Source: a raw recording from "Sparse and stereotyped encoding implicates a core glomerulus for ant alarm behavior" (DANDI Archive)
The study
The authors image odour-evoked calcium signals in the antennal lobe, the brain's first smell centre, of living clonal raider ants (Ooceraea biroi), using alarm pheromones, general odorants and a paraffin oil control. They ask how alarm pheromones are represented across glomeruli, and how alike this is between individuals.

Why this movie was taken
It is one of many trials in the unilateral alarm pheromone set, not chosen for what it shows. A worker aged 98-104 days (ie1-DsRed, ObirOrco-QF2, 15xQUAS-GCaMP6s) received 0.75% 4-methyl-3-heptanol from 2.3 to 7.3 s. GCaMP6s in olfactory sensory neuron axons brightens as calcium rises. Two-photon imaging of the right antennal lobe; up is lateral, right is anterior, though the picture may be rotated or mirrored. 40 volumes, 0.83 per second, 0 to 47.18 s; 0.385 µm pixels. Left: fluorescence, maximum projection of 8 of 33 planes (35-140 µm deep, 15 µm apart), dim planes brightened. Right: largest dF/F among those planes against the first two volumes, black 0% or less to white +150%; falls are not shown. Sideways shifts were corrected plane by plane; depth drift and bleaching were not. Tissue movement can cause speckle, patches or bright edges on the right.

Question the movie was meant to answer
Does calcium in the antennal lobe change around the odour, and if so where, when and for how long, as distinct from movement?

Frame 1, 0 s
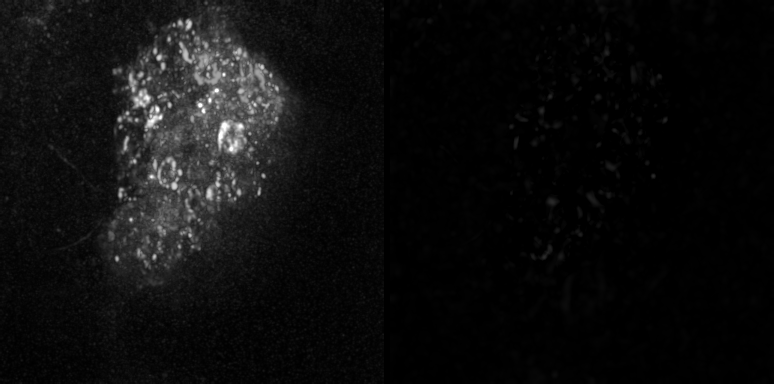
The olfactory sensory neurons shown here have their cell bodies in the antenna and send axons into the antennal lobe, where axons from neurons sharing an odorant receptor generally converge on one glomerulus. Orco, the co-receptor these receptors need, drives GCaMP6s, so the signal reports calcium in the sensory input rather than in projection neurons or local interneurons. When an odorant opens the receptor–Orco channels, spikes reach the terminals and calcium enters, supporting transmitter release. The trial asks which of this ant's roughly 500 glomeruli receive input driven by 4-methyl-3-heptanol, an alarm pheromone, and for how long.

The odour is still 2.3 s away, and the lobe is at rest. Resting GCaMP6s outlines the lobe, with a few ring-like profiles that probably mark axons ending around glomerular rims, as in other Hymenoptera. The many bright specks could be axon bundles, swollen terminals or, in a worker this old, autofluorescent granules. High resting brightness, as in the strong profile near the lobe's centre, may reflect dense axons or more indicator, and does not by itself mean activity. The dF/F map holds only faint, scattered flecks, with no glomerulus standing out; since this volume is half of the baseline, near-zero values are expected.

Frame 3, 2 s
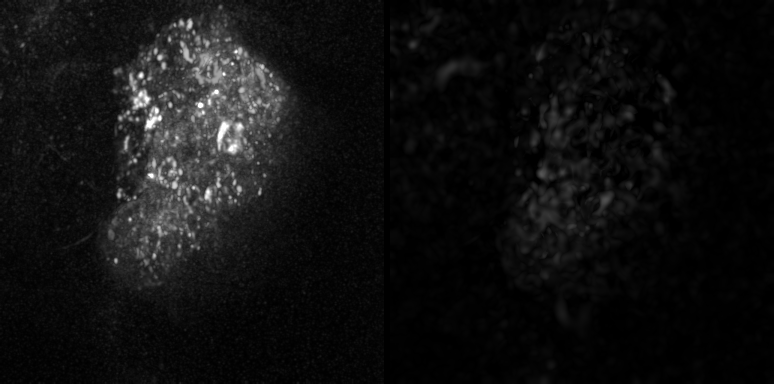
The antennal lobe has probably shifted or tilted slightly, and no glomerulus yet shows a distinct calcium response. This third volume starts at about 2.4 s, just after the nominal odour onset, so the vapour has had little time to reach the antenna, open receptor–Orco channels and drive spikes to the terminals. In other trials of this set, clear glomerular responses begin only at about 7–8 s. The volume at 1 s was still quiet. Now a weak dF/F rise, far below the map's ceiling, spreads as patches and curved edges through much of the lobe. Fluorescence climbs by roughly 13–15% in its middle and medial parts but does not rise at the anterior edge.

Depth movement explains this best. The strong profile near the lobe's centre and the ring beside it change outline rather than simply brightening. Outside the lobe, one fine process shortens while a broader one comes into view with its own dF/F streak. A very early, broad sensory input cannot be excluded, because each volume takes about 1.2 s to scan. Real odour-driven input should build up in the same compact glomeruli over later volumes, without their outlines changing.

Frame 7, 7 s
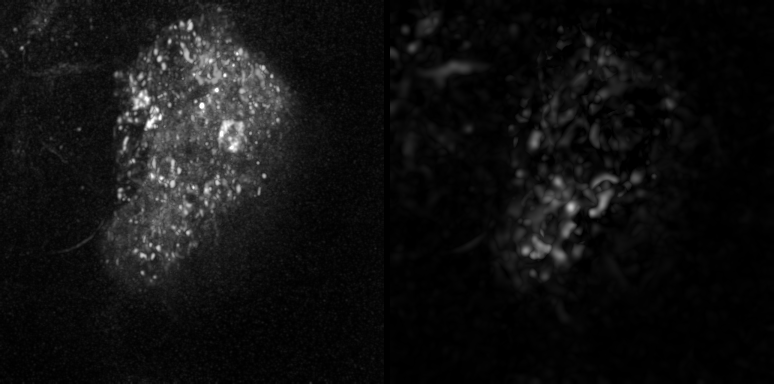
The lobe keeps drifting in depth through the odour pulse, and no glomerulus gives a convincing calcium response. The strong central profile opens from a crescent into a fuller, speckled ring, the ring-shaped profile nearer the medial end breaks up into separate specks, and fine processes outside the lobe come into view. These are probably different slices through the same axons, not axons filling with calcium. The medial lobe stays about 13% brighter than at the start while the anterior edge falls about 6%, as tilting could produce.

dF/F does rise over these 5 s, mainly in the medial part. There, a cluster of specks and curved bands appears by 5 s and strengthens by 7 s, and a separate compact spot brightens at 7 s, as the odour nominally ends. In other trials of this set, glomeruli begin to respond at just this time, so some sensory input could be hidden here. However, the bands trace edges rather than whole glomeruli, one was already faintly present at onset, and a streak outside the lobe brightens too. Odour-driven calcium should rise in a fixed outline and then decay over many seconds, whereas displacement should change the outlines and come and go with them.

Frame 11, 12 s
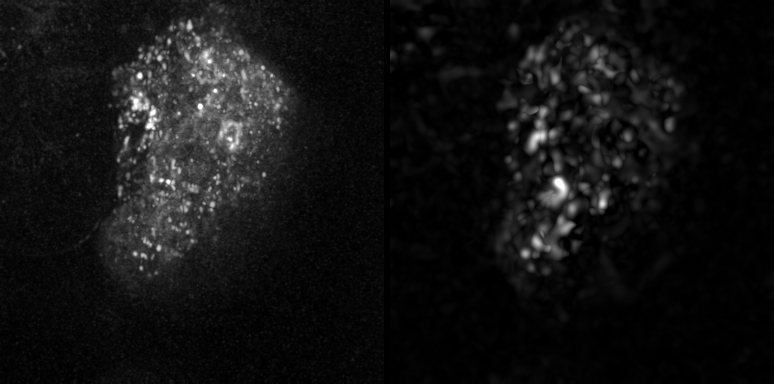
One spot in the medial half of the lobe is the best-timed candidate so far for local axonal calcium, but depth movement explains most of this interval. The spot brightens sharply between 7 and 8 s and stays through 11 s while the central ring hardly changes. It is probably no larger than one glomerulus. Its timing fits an odour response: in another ant given the same odour and dose, one glomerulus rises at 7–8 s, peaks near 10 s and is still strong at 12 s. A closely related study with the same kind of setup also measured peaks late, in volumes 9–14 (PMC11265976). Persistence nearly 5 s after the nominal odour end is therefore no argument against calcium.

Its structure is the stronger argument. The spot's peak lies over a pair of bright specks that appear as the lower side of the ring-shaped profile breaks up. Fluorescence averaged over that patch barely rises between 7 and 8 s, so existing signal has mostly been rearranged. The neighbouring spot, already present at 7 s, holds and then weakens slightly by 12 s, while the curved bands fade by 8 s and return by 11–12 s, unlike simple odour-driven decay.

At 12 s the lobe evidently shifts again: dF/F speckle spreads throughout, the ring thins, and processes outside fade. The candidate's extra brightness and wider, fan-like patch are therefore not clear evidence of growing sensory input.

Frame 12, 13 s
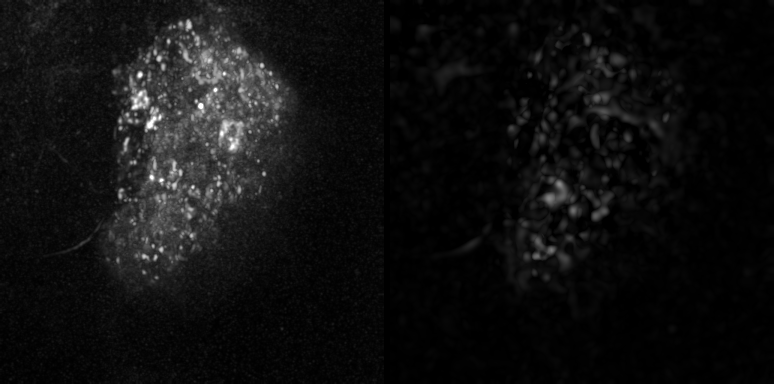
The lobe mostly shifts back toward its earlier depth, so the widespread rise at 12 s was mainly brief movement rather than a late wave of sensory input. Within one volume (about 1.2 s), dF/F speckle dims across almost the whole lobe. At the same time the thinned central ring becomes fuller, and the fine process outside the lobe reappears, in fluorescence and as a faint dF/F streak. Calcium falling in axon terminals would not by itself bring these structures back into view.

The candidate spot in the medial half dims along with everything else, so much of its peak at 12 s was probably displacement too. It still stands out, now as a curved band beside a rounder patch, roughly 6 s after the odour ended. Lingering calcium in one glomerulus's axons remains possible, but its changing outline fits tissue still displaced from baseline at least as well. The new faint elongated streaks near the central ring probably mark processes entering the sampled planes.

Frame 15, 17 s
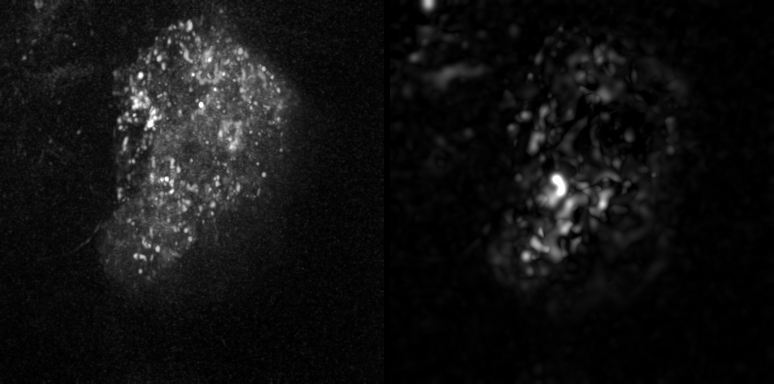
The candidate spot now behaves like axons moving in and out of the sampled planes, not like a lasting calcium response. Faint at 13 s, it flares into a compact hook at 15 s, loses nearly two-thirds of its dF/F at 16 s, and returns at 17 s in the same hooked shape, slightly brighter than before. GCaMP6s could brighten this fast, but so deep a fall within one volume (about 1.2 s) is hard to square with its slow decay; in another ant given the same odour, one glomerulus took about 8 s to fall to half its peak. That slow decay also means lingering odour-driven calcium is not excluded by time alone, nearly 10 s after the odour ended. The alternation is what speaks against it. The lobe is probably rocking between depths, perhaps with muscle or gut contractions, and the spot was also bright during the 12 s shift.

A slower drift lies underneath. Patches in the medial part persist even through the dip at 16 s and are stronger by 17 s, the central ring thins, and tissue outside the lobe brightens as the fine process fades. These medial rises fit lasting displacement better than sensory input.

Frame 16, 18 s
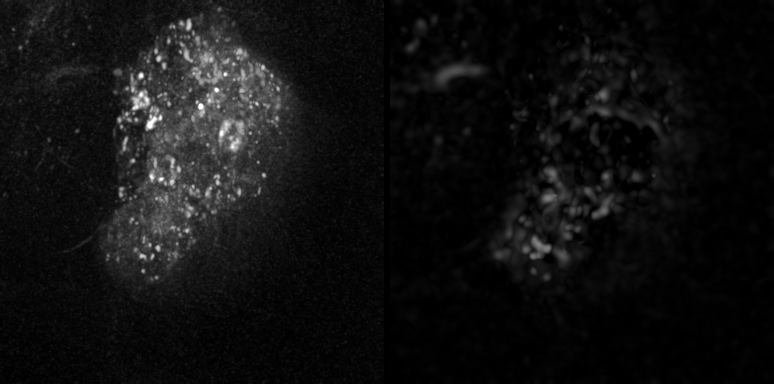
The lobe swings back toward its earlier depth, and the candidate spot disappears with the displacement, which further weakens the case for an odour response there. Within one volume the bright hook is lost, leaving only dim patches nearby. At the same place, the axons that looked like separate specks at 17 s form a ring again. The central ring also fills out, and the fine processes outside the lobe return. The hook was therefore probably part of this same ring-shaped profile, perhaps one glomerulus's rim, cut at another depth. Falling calcium should dim these axons without rebuilding their outline, and GCaMP6s would normally decay more slowly.

The return is incomplete. Some medial patches persist, though dimmer, and a faint curved dF/F band now arches around the region of the central ring, following an edge rather than filling a glomerulus. This fits residual displacement more than 10 s after the odour ended; weak calcium changes could still be hidden beneath it.

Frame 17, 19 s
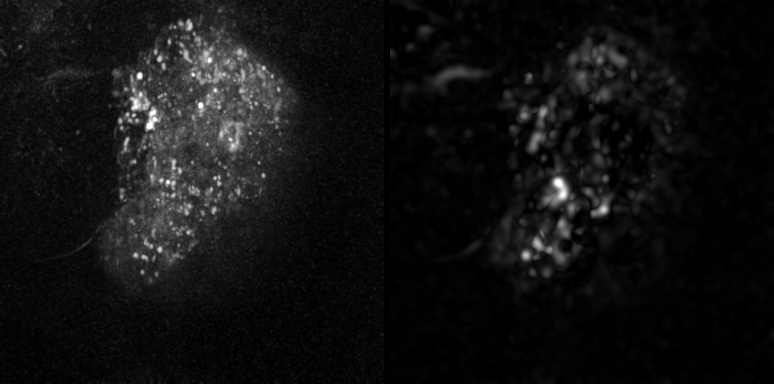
The antennal lobe swings away from its earlier depth again, and the bright hook returns with it, so this is probably a third pass of the same axons through the sampled planes rather than new sensory input. The hook has now been present at 15, 17 and 19 s and nearly absent at 16 and 18 s. As it reappears, the ring-shaped profile beside it breaks back into separate specks and the central ring thins. Calcium entry could brighten these axons but should not dismantle their outlines. Alternation at almost every volume suggests rhythmic tissue movement, whose true rate could be faster than this sampling can show.

The displacement is not an exact repeat of 17 s. The fine processes outside the lobe remain visible, the curved band around the central ring is gone, and patches emerge laterally and along one side of the lobe. The tissue may be tilting or deforming unevenly. Nearly 12 s after odour offset, no separate glomerular response is convincing.

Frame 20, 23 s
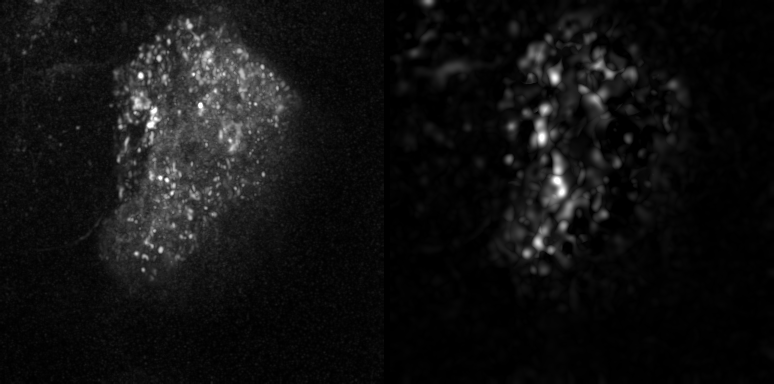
The antennal lobe stays displaced and then moves further by 23 s, so the widespread dF/F rise nearly 16 s after the odour is probably movement rather than delayed sensory input. The hook persists through 21 s, dims without vanishing at 22 s and brightens again at 23 s. This breaks the near-alternation I described at 19 s, so the movement is irregular or poorly sampled rather than clearly rhythmic.

A narrow segment appears beside the hook at 22 s and strengthens at 23 s, roughly in line with spots along the lobe's side. These may be parts of an axon bundle or glomerular rims entering the sampled planes. At 23 s, new patches also arise in the lateral lobe, while the bright axon cluster along its side and the fine processes outside it fade, much as at 12 s. Calcium entry alone would not make structures outside the lobe fade. Spontaneous activity in some axons remains possible, but no compact glomerulus stands apart from the movement.

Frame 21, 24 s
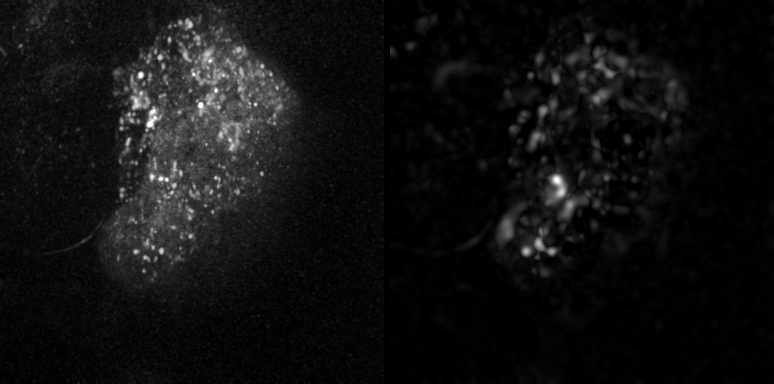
The antennal lobe swings partly back toward its earlier depth, so most of the widespread dF/F rise at 23 s was brief displacement rather than delayed sensory input. Within one volume, the lateral patches and the spots along the lobe's side dim, and the narrow segment beside the hook disappears, while the fine process outside the lobe returns.

The return is uneven. The hook keeps its shape and nearly all its brightness, unlike at 18 s, when it vanished as the lobe swung back. Lingering or spontaneous calcium in those axons is therefore not excluded, but the same place has switched on and off with movement before, and the odour ended nearly 17 s ago. A broad, curved dF/F patch also appears along the lobe's medial margin, together with a streak along the outside process. This pairing fits the border tilting or sliding into the sampled planes better than one glomerulus receiving input.

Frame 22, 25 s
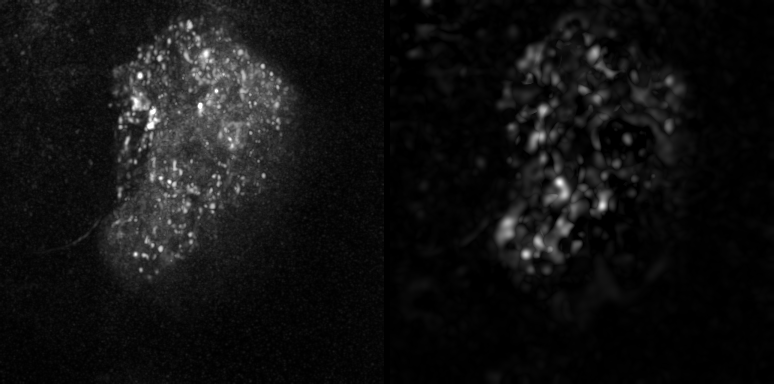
The antennal lobe moves away from its earlier depth again, so this new scatter of dF/F rises, nearly 18 s after the odour ended, is probably displacement rather than sensory input. Within one volume, patches brighten along the lobe's side, through its medial half and in the lateral part. The curved band around the central ring, seen at 18 s, also returns as the ring becomes patchier. The axons along the side look more drawn out, and the fine process outside the lobe changes course and loses most of its dF/F streak, which calcium in the lobe's axons would not cause.

The hook dims a little but keeps its shape, while a compact spot appears between it and the central ring. The medial-margin patch strengthens even as the outside streak fades, so their pairing at 24 s was weaker evidence for shared movement than I suggested. Spontaneous calcium in those axons remains possible, but so many simultaneous changes favour uneven tilting or deformation.

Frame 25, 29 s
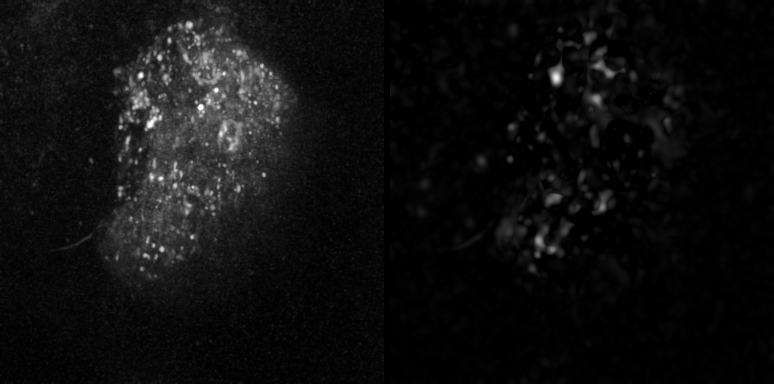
The antennal lobe swings back toward its earlier depth at 29 s, though not as closely as at 18 s, and most of the dF/F rise collapses with it, so the signal of the past several volumes was mainly displacement. At 27 s the lateral patches soften and the outside process sharpens. At 28 s the scatter returns and that process fades, and one volume later the central ring fills out and the process reappears. The hook, steady at 27 s, breaks up at 28 s and shrinks to a small wedge by 29 s, while the medial-margin patch also dims sharply. Their joint loss as the ring recovers weakens the lingering calcium I left open at 24 s. The lobe as a whole is now about 15% dimmer than at the start, and since falls are not shown, this exaggerates how empty the map looks.

One compact patch in the lateral lobe runs against this fall, appearing at 28 s and brightening at 29 s. Spontaneous calcium in a few axons is possible, but the odour ended nearly 22 s ago, and its thread-like tail suggests a process entering a sampled plane.

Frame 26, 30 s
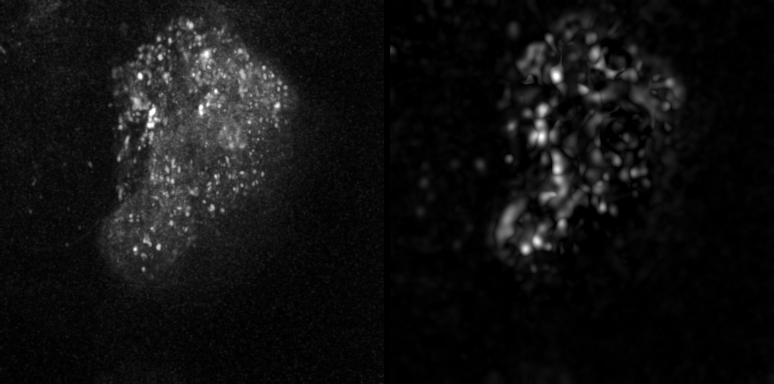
The antennal lobe is thrown away from its earlier depth again, in its largest excursion of the recording so far, so this broad dF/F rise nearly 23 s after the odour is most likely displacement. Within one volume the central ring dissolves into faint haze and leaves a mostly dark patch in the map, while the fine process outside the lobe all but disappears. Elsewhere, dF/F rises in a chain of patches running along the lobe's side toward its medial half, probably an axon bundle or a row of glomerular rims entering the sampled planes. A curved band also returns along the medial margin, where the lobe's rounded border now shows more clearly. Sensory input would not dim the outside process as it brightened these axons.

The compact lateral patch keeps its shape and brightness through this swing. Spontaneous calcium there remains possible, but a process that stays within a sampled plane would look the same.

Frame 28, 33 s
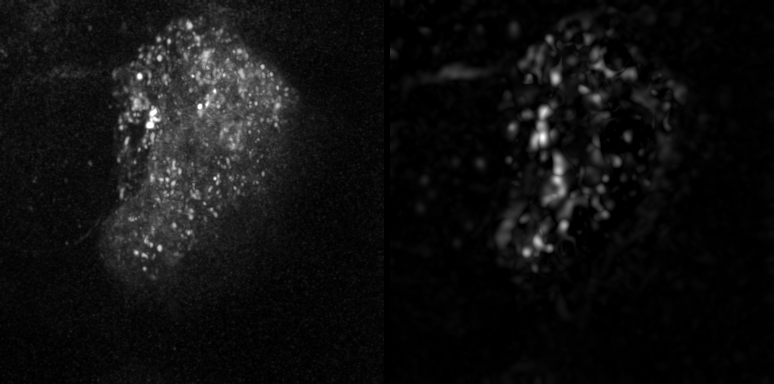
The antennal lobe stays displaced from its earlier depth but is still shifting, so these changes, 24–26 s after the odour, again look like movement rather than sensory input. The central ring does not recover, leaving a dark patch in the map with one speck inside. The chain of axons along the lobe's side keeps much of its dF/F and, after altering at 31 s, closely regains its 30 s layout, as a partly lasting offset would produce.

At 31 s the compact lateral patch brightens, and a short oblique band flares between it and the central ring. By 33 s the patch has dimmed and the band is reduced to small spots. Spontaneous calcium in a few axons is possible, but the band's near-loss within one volume is fast for GCaMP6s. Meanwhile the medial-margin band fades and a process outside the lobe gains a bright dF/F streak, so tissue there is also moving through the sampled planes.

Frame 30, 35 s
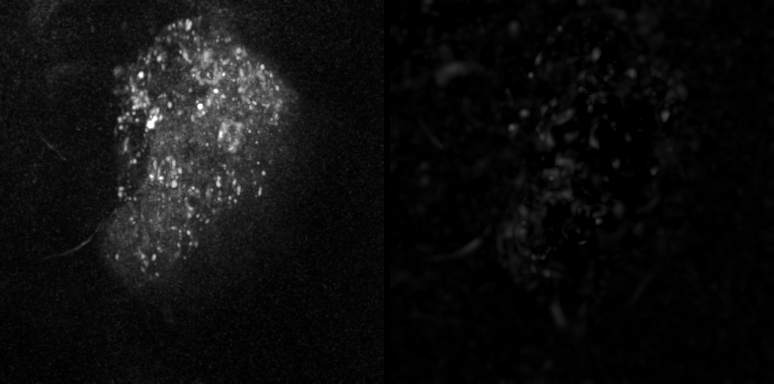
The antennal lobe swings back close to its earlier depth, more closely than at 29 s, and the chain of dF/F patches collapses, so that chain was mainly displaced axons rather than lasting calcium. The chain barely changes at 34 s, then almost all of it disappears within one volume (about 1.2 s). In that same step the central ring and the ring-shaped profile in the medial half regain their outlines, and the fine process outside the lobe sharpens. Decaying calcium could dim these axons, but it would not rebuild their shapes, and so abrupt a loss after several steady volumes is unlike GCaMP6s decay.

The match to baseline is incomplete: faint medial patches remain, the fine process carries a weak dF/F streak, and the more lateral outside streak shrinks to a dim patch. Nearly 28 s after the odour, no glomerulus stays bright once the tissue returns. The lobe is, however, about 13% dimmer than at the start, so a weak response could still be hidden by residual displacement or bleaching.

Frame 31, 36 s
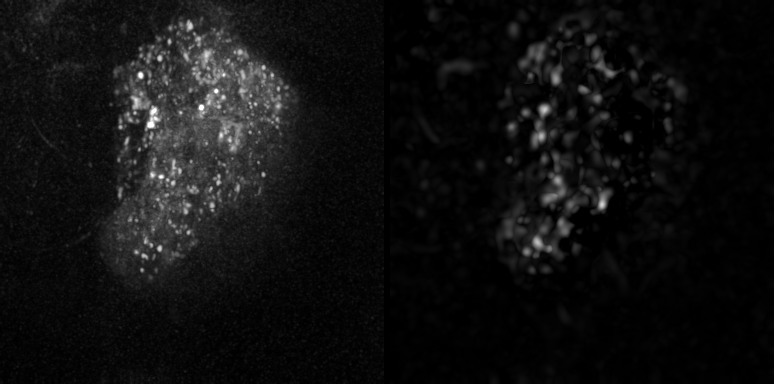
The antennal lobe is displaced again within one volume (about 1.2 s), so this dF/F rise, nearly 29 s after the odour ended, is most likely movement rather than sensory input. As patches brighten through the lateral lobe, along its side and into the medial half, the central ring thins and the medial ring-shaped profile breaks back into specks. The fine process beside the medial lobe fades by about half and loses most of its dF/F streak, while a thin process farther out shifts and gains a streak. Calcium entry could brighten axons, but it would not take apart these outlines or move processes outside the lobe.

The rise is uneven: the flank around the central ring stays mostly dark in the map, while a cluster of specks at the medial end stands out more strongly in fluorescence as well. This fits tilting or deformation that carries different axons into the sampled planes. The strongest compact patches could hide spontaneous calcium, but none stands apart from the shift. The near-baseline position at 35 s was therefore only brief.

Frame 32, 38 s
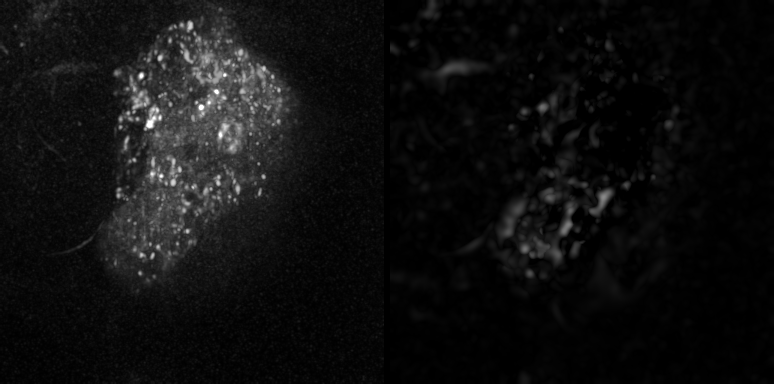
The antennal lobe swings back toward its earlier depth within one volume (about 1.2 s), so most of the dF/F rise at 36 s was displacement, not late sensory input. The lateral half and the axons along the lobe's side lose nearly all their patches. Meanwhile the central ring fills out again around a dark middle, and the fine process outside the lobe returns. Falling calcium could dim the axons but would not restore these outlines.

The medial half recovers less completely. A compact patch on its flank dims and stretches into a hooked shape, an elongated band lies beside it, and a broad band reappears along the medial margin. Lingering or spontaneous calcium in those axons cannot be excluded 30 s after the odour. However, the patches change shape, and streaks on processes outside the lobe strengthen too. Residual tilt or deformation, greatest medially, is therefore the likelier cause, with no glomerulus clearly active.

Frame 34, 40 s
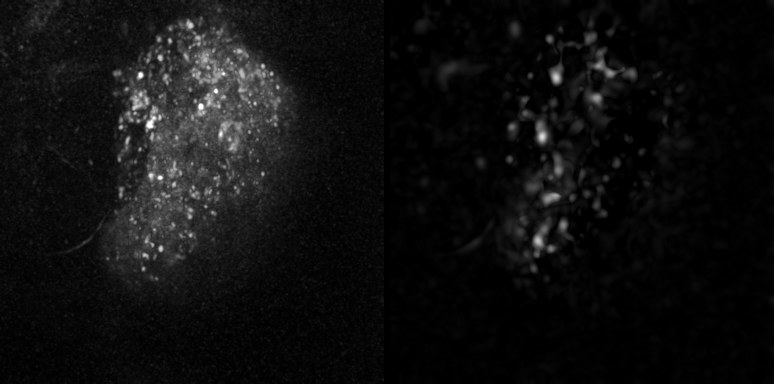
The antennal lobe is displaced again by 40 s, so this new dF/F scatter, nearly 33 s after the odour ended, is probably movement rather than sensory input. At 39 s the tissue mostly holds its position, though the medial-margin band fades and a rounded, roughly glomerulus-sized patch appears in the medial half. One volume later that patch is replaced by a smaller wedge, the hooked patch on the flank is lost, and compact patches brighten in the lateral lobe, along its side and at the medial end. The medial ring-shaped profile breaks into specks and the more lateral process outside the lobe fades, which calcium entry into these axons would not cause.

The central ring only dims, and the fine process near the medial lobe keeps most of its brightness, unlike at 36 s, so the displacement is probably a different tilt or deformation. The strongest patch along the side was already forming at 39 s. Spontaneous calcium there is possible, but it brightens along with the wider shift.

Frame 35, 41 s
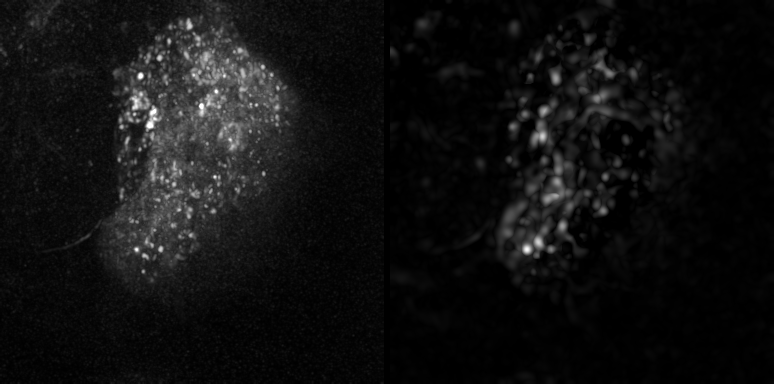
The antennal lobe moves further from its earlier depth rather than swinging back, so this broader dF/F rise, about 34 s after the odour ended, is again most likely displacement rather than sensory input. Within one volume, the curved band seen at 18 and 25 s returns, arching around the region of the central ring, and the medial-margin band reappears. Both trace borders instead of filling glomeruli. The axons along the lobe's side look brighter and more drawn out, as at 25 s, while the fine process outside the lobe straightens and shifts course, which calcium in the lobe's axons would not cause.

Most compact patches from 40 s, including the wedge in the medial half, keep their places, so the new shift adds to the old one. A very bright spot appears at the medial end, where a distinct speck also emerges in fluorescence. Spontaneous calcium there is possible, but a speck entering a sampled plane explains it more simply.

